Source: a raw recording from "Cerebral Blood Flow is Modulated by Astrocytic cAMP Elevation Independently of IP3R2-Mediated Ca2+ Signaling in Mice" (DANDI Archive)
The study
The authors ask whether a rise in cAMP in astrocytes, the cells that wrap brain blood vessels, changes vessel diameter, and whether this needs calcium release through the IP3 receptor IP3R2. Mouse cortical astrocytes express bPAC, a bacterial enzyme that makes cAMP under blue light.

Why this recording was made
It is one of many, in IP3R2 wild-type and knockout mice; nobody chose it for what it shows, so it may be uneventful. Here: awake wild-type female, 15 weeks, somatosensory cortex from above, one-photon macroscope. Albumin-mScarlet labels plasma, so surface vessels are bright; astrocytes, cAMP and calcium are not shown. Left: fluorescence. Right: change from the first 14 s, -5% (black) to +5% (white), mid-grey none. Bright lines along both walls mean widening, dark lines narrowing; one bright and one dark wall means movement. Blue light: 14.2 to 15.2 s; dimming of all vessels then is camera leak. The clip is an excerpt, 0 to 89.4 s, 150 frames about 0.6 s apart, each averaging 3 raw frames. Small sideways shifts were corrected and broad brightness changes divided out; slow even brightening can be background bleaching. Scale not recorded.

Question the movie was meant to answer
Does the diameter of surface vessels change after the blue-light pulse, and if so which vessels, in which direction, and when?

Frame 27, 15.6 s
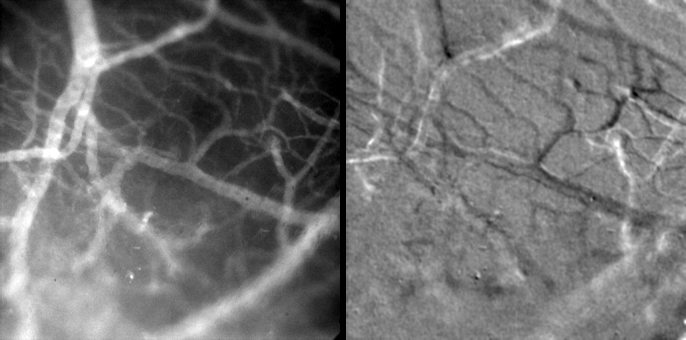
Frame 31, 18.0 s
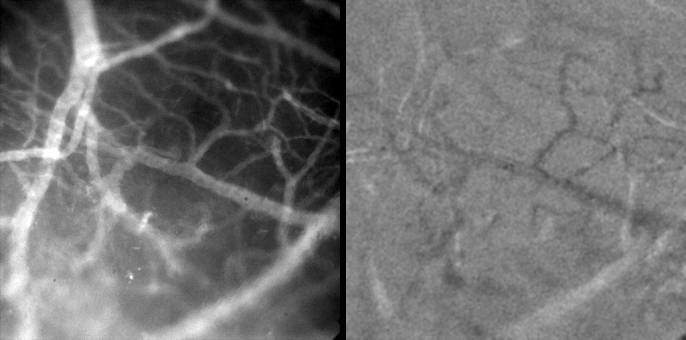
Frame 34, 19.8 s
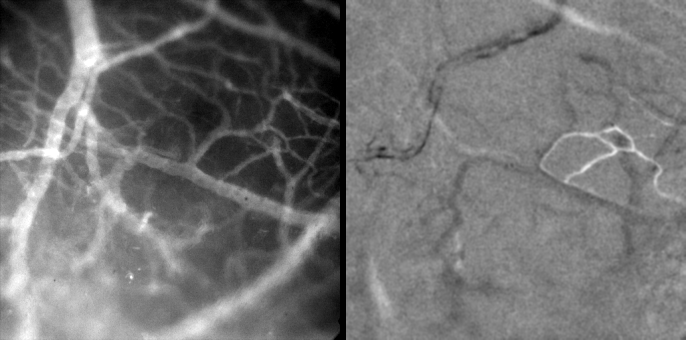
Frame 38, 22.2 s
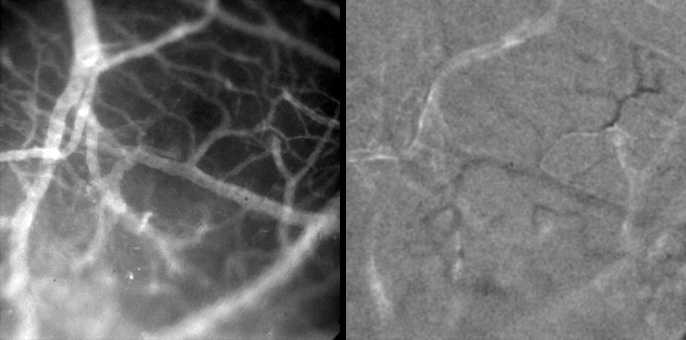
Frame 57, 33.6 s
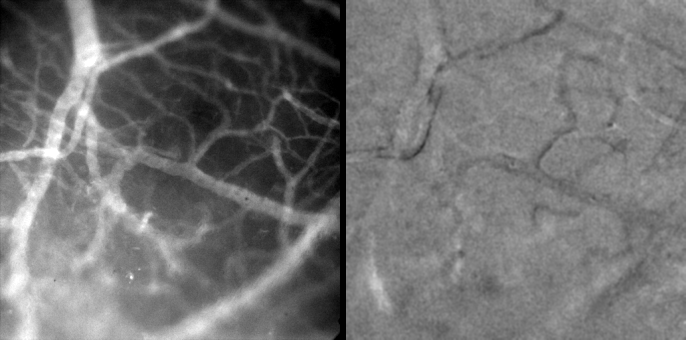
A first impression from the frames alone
Dark patch in the vein accompanies fork dilation early but is weak or absent in later dilations of similar strength. Seen: when the fork is wide, the vein just past the crossing is clearly dark at 15.6-17.4, 33.0, 37.8, 45.0, 48.0, 55.8-56.4 and 61.2-61.8 s. At 68.4, 71.4, 80.4 and 84.0 s the fork is again strongly wide, but the patch is faint or missing and the arterial brightness runs nearly unbroken across the crossing. Inference: simple compression by the dilating artery should give a similar patch each time. Either vein pressure, filling or red-cell content changed after about 65 s, so that compression no longer showed, or the patch was mostly red-cell-rich flow that often coincided with dilation. A local vein squeeze by an overlying artery would be an unusual arteriovenous interaction on the brain surface.

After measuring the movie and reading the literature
Vein's dark patch follows whole-vein dimming
A spot on a brain-surface vein that darkened when a crossing artery widened, but less so late in one recording, rises and falls with the whole vein upstream, so it is no good evidence that the artery squeezed the vein, though the late weakening is only partly explained.

In this awake mouse a collecting vein is crossed by the stem of a forked artery and soon joins a larger vessel. The first reader saw the stretch beyond the crossing go dark during early dilations but hardly in later ones. This is partly confirmed. With the fork equally or more dilated, the patch averages -1.28% at 30-65 s and -0.90% later. The difference is graded: the patch reaches -1.74% at 74.4 s and is dark at 52.8 s with the fork almost narrow.

Two limits come first. Depth imaging, which would decide whether artery and vein touch, is not available. And the explanation below covers 0.18 of the 0.39% late weakening; the rest is a slow local drift whose cause I did not find.

The informative comparison is with the vein upstream of the crossing, where the artery cannot squeeze it locally. Fourteen of 17 patch troughs coincide with a trough there, against at most 11 in shifted controls; 11 of 17 coincide with a fork peak, no better than chance. Correlation with the vein is 0.92, 0.88 and 0.85 before the pulse, early and late, and dark episodes run the length of the vein. So the patch's rises and falls are the vein's own. About half of its depth during dilation is this shared signal; a constant offset and a small fork-locked term make up most of the rest. Why the whole vein dims is untested. Red cells look dark in this label in capillaries, so content or flow is plausible, and focus is not fully excluded.

A fork-locked term remains just past the crossing and speaks for a squeeze: it is near zero farther upstream, and remote tissue does not remove it. But it lies at the upper wall and in the tissue outside, and it disappears when the tissue beside the patch is subtracted (+0.10 grey levels, p 0.63), while the vein relation stays (r 0.90). A dark surround left by image processing is the likelier source. The patch narrows slightly with dilation, as does the vein upstream.

In the one other testable crossing, same mouse, there is no extra darkening beyond the artery. Moderate same-vessel flicker appears in three of five other movies.

The source paper could not be found. The nearest paper opened reports locomotion-linked haemoglobin falls in draining veins, not a crossing squeeze. Interest is low; the lesson, from one vein, is to reference vein brightness to the same vein upstream.

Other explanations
- Local squeeze by the dilating artery (~7% as main cause; ~20% as minor contributor). For: local fork term and patch narrowing above. Against: fork term vanishes when adjacent tissue is subtracted; excess at 40-65 s is similar with the fork narrow (-0.44, n=8) and wide (-0.49, n=17); the vein upstream dims too.
- Venous pressure or filling changed after ~65 s so that compression stopped showing (~5%). For: upstream vein brighter in late dilations (-0.58 vs -0.81). Against: vein-wide dark episodes continue at 74, 79 and 86 s.
- Dark surround from dividing out broad brightness, or displacement (~65% as source of the fork-locked remainder). For: vessel-free tissue vs fork r -0.81; result of local subtraction; lower-stem centroid slope -0.42 px per 1% fork, r -0.88, which could also be uneven brightening. Against: remote-tissue regression does not remove it; tissue only on one side was subtracted.
- Focus or field motion causing the vein flicker (~10%). For: fine vessels dark at 15-17 and 48 s. Against: residual shift sd 0.02 px, sharpness vs vein r 0.16.

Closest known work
- PMC11931294 (passages opened), nearest: in awake mice locomotion gives a fast total-haemoglobin fall in large draining veins; authors suggest intracranial pressure may compress them. Same: venous change near arterial dilation, awake mice. Differs: haemoglobin not plasma label, no artery-vein crossing, behaviour recorded.
- PMC9606131 (passages opened): the plasma label; red cells appear as dark stripes in capillaries. Makes red-cell content plausible; no surface-vein flicker in passages read.
- PMC10487464 (passages opened): same label through thinned skull in awake mice; spontaneous arteriole fluctuations. No vein patch in passages read.
- PMC4181491 (abstract only): dural vessels constrict in locomotion.
Left as new: at most the description of vein-long plasma dimming in one vein. Searches for crossing compression found nothing on point; one further search was refused for quota.

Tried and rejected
- Constant patch-to-fork relation: rejected, fork-only R2 0.28; patch troughs meet fork peaks no more than chance.
- Vein alone explaining the early-late change: rejected, 0.18 of 0.39%. Vein-matched excess still differs: -0.55 (n=10) vs -0.36 (n=14). At fork peaks alone it does not clearly: -0.45 (n=10) vs -0.40 (n=6).
- Excess by 10 s bin is a slow hump (-0.23 at 20-30, -0.50 at 50-60, -0.24 at 80-90 s); cause not found.
- Same-mouse 16130412: artery coefficient -0.14 upstream, -0.16 beyond, +0.37 at the crossing, so no patch beyond.
- Flow direction from lag: r 0.65 vs 0.52 at +/-1 frame, too coarse at 0.6 s.
- Saturation: none in the patch.
- Projection, averaging, excerpting: one-photon imaging sums overlapping depths, so the artery hides the vein at the crossing and its blur can alter neighbours. Three-frame averaging (0.6 s) hides fast red-cell movement but cannot make minute-long trends. Division of broad brightness could have produced the fork-locked part. The 14 s baseline and excerpt (450 of 1600 raw frames) mean '65 s' has no special standing.
- A plotting error in a check was redone in a check.

